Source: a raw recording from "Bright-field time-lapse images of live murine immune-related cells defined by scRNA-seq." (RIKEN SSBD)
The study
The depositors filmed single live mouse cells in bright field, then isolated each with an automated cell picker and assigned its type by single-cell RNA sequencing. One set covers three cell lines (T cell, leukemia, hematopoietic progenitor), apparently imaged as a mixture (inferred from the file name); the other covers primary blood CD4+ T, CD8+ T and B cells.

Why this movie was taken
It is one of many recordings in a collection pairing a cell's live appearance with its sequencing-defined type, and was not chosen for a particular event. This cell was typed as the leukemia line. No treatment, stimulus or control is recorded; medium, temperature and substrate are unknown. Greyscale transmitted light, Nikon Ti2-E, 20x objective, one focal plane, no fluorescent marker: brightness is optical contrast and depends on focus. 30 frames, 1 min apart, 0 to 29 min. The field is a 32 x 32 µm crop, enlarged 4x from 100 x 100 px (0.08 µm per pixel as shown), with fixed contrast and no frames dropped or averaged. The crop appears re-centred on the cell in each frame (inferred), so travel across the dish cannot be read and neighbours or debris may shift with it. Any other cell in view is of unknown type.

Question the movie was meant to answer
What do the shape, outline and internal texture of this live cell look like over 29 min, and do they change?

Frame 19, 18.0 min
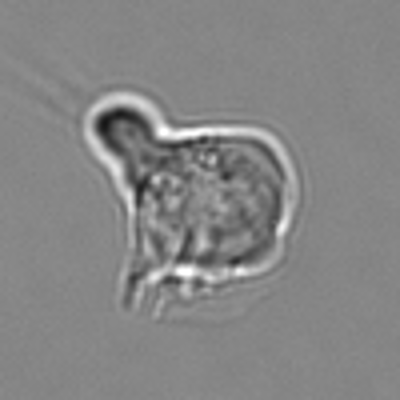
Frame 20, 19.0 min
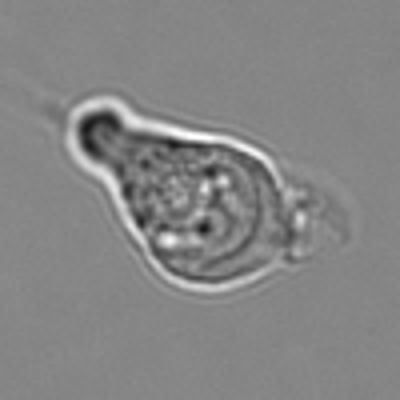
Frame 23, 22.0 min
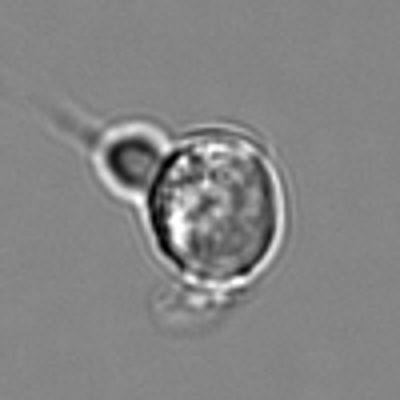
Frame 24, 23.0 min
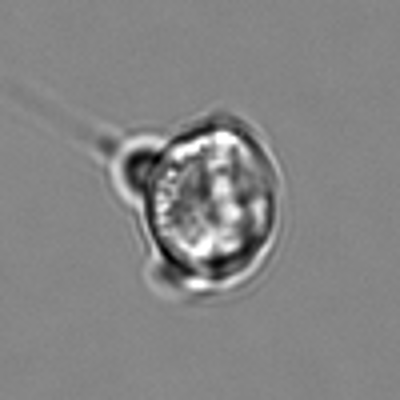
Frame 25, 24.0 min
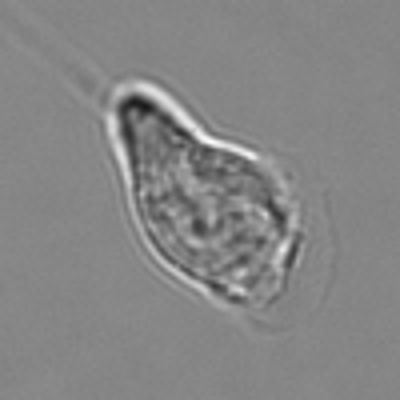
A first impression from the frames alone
Near-complete loss of front and elongation, then re-polarisation within one minute around the same rear. Seen: the cell shortens to about 15 µm, its lamella is lost and its knob almost merges with the body. One minute later it is a tapered cell with a new thin lamella opposite the same rear, still marked by the trailing line. The new front does not arise from either visible stub of 23 min. The milder 5-7 min compaction also recovers around the same rear. Established: in leukocytes generally, rear actomyosin can suppress fronts nearby. Inference: the rear, or its tether, holds a polarity memory that survives loss of the front, so the cell may reset its front without resetting its axis. Front-led polarity models would predict more frequent rear relocation.

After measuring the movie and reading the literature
Leukemia cell rounds up, keeps its tail
In one mouse leukemia cell the body pulled itself nearly into a ball three times in half an hour and stretched out again, but its tail knob was visible in all 30 frames, so the tail was kept rather than remembered.

The test that the memory claim needs, losing the rear and re-choosing it, did not happen in this movie. The knob is visible in 30 of 30 frames and in 3 of 3 compactions.

The contraction itself is real. The longest outline diameter falls from 21.5 to 17.3 µm between 21 and 23 min, the shortest in the movie, and projected area falls from 195 to 166 µm2; two minutes later the cell measures 23.4 µm. Similar compactions occur at frames 6-7 and, more mildly, 12-13. Background is steady, saturation is negligible and no frame repeats. The lens-like interior suggests that the body rounds and thickens. Focus adds to the look but would not by itself move outline, area and veil together. Re-centring the crop cannot create a shape change.

The wording needs correcting. At 22 and 23 min the knob is still a haloed lobe joined to the trailing line. A veil remains at 22 min, and the lower-left stub of 23 min looks like its remnant. The next veil forms elsewhere, but the front moves a median 33 degrees per minute on a coarse measure, so fresh origin cannot be shown. The axis is not held unusually well either: knob angle changes by 11, 18 and 25 degrees across the three events, and 70%, 41% and 19% of all three-minute windows change as much or more. That speaks against a special hold on the axis during compaction.

Other cells support only a modest reading. In leukemia cell plate11_9 a knob marked by a dark spot persists in 4 of 4 compactions picked by eye. Plate15_75 loses its knob and stays round for about 13 frames, then re-extends on roughly the same side before protruding elsewhere; one event in a cell free to rotate decides nothing. Plate1_91, with no lasting rear, protrudes at scattered angles. Two movies of other lines show no clear uropod.

So, in 2 of the 4 leukemia cells examined, the body and front contract around a retained rear. That the knob is a uropod, and whether the line anchors it or myosin-rich cortex suppresses fronts nearby, is inference without markers. The nearest paper opened, PMC8595366, shows that RhoA/ROCK/myosin II makes a strong rear refractory in HL60 cells and cites earlier directional memory. T-cell work shows uropod components clustering after shape is lost. The source record reports none of this, and no dataset paper was found. What is left as new is a label-free example in this line: ordinary leukocyte behaviour, not evidence for polarity memory.

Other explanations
1. How the rear is held, mechanical anchoring by the line: about 50%. For: the line meets the knob at frames 23-25. Against: none decisive. Line-direction fits (133, 151, 151 deg at frames 23-25; no usable fit at frames 21-22) do not track the knob angle (152, 148, 125 deg), so they do not support tight alignment.
2. How the rear is held, rear myosin II/RhoA suppressing fronts: about 40%, may act with rival 1. Established in HL60 cells; no marker here.
3. True polarity memory surviving loss of the rear: below 10%. Not tested in the main cell, as the rear is not lost. Plate15_75 is the only candidate event and is ambiguous.
4. Focus or lift-off alone: about 5%. Rounding changes focus, but area, outline and veil change together in 3 events.
5. Chance: if the rear were re-chosen at random, landing within 25 deg has probability about 0.14 (25/180) for the featured event. Not the main reading, because the knob is seen throughout, but it shows how little one event proves.
6. Loss and regrowth of the knob between frames: unlikely (below 5%), as it is present in both compacted frames; not excluded within a 1-min gap.

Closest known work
Nearest opened: PMC8595366 (passages read). HL60 neutrophil-like cells; the rear of strongly polarised cells is refractory to new receptor input through RhoA/ROCK/myosin II, and some cells reverse transiently then return to their original direction. Same: a persistent rear constrains the axis. Differs: optogenetic stimulation in channels with reporters; spontaneous rounding with a retained tail was not described in the passages read. It summarises Prentice-Mott 2016 (its ref 12), in which a subset of cells kept directional memory after chemoattractant removal and reintroduction, partly moesin-linked: nearest to the 'memory' claim, but not found and not opened.
PMC2808253 (passages read): in T cells microtubules are needed for a stable uropod; uropod receptors and ERM proteins still cluster when it is lost. Same: rear identity can outlast shape. Differs: drug-treated cells.
PMC2276041 (passages read): T-cell migration review; adhesive uropod about 3-5 µm long, temporary spherical states.
PMC10553818 and PMC7010256: search openings only, not opened.
Left as new: only a label-free example in this leukemia line of body compaction with the tail retained.

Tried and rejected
Automatic knob finding failed at frames 6-7 and gave no output for plate11_9, so those knobs were placed by hand or located near a hand mark, with body centres by eye. The veil measure includes halo slivers. The line fit is unreliable where contrast is weak. A test of whether the knob is unusually steady across compactions came out negative. Raw data handling: the crop seems re-centred and enlarged 4x, without averaging or dropped frames per the record. Re-centring can shift position but not create shape change or alter the knob's angle to the body; enlargement limits fine detail of veils. Travel cannot be read, so 'front' and 'rear' are inferred from shape. This excerpt was chosen by the first reader for its event.

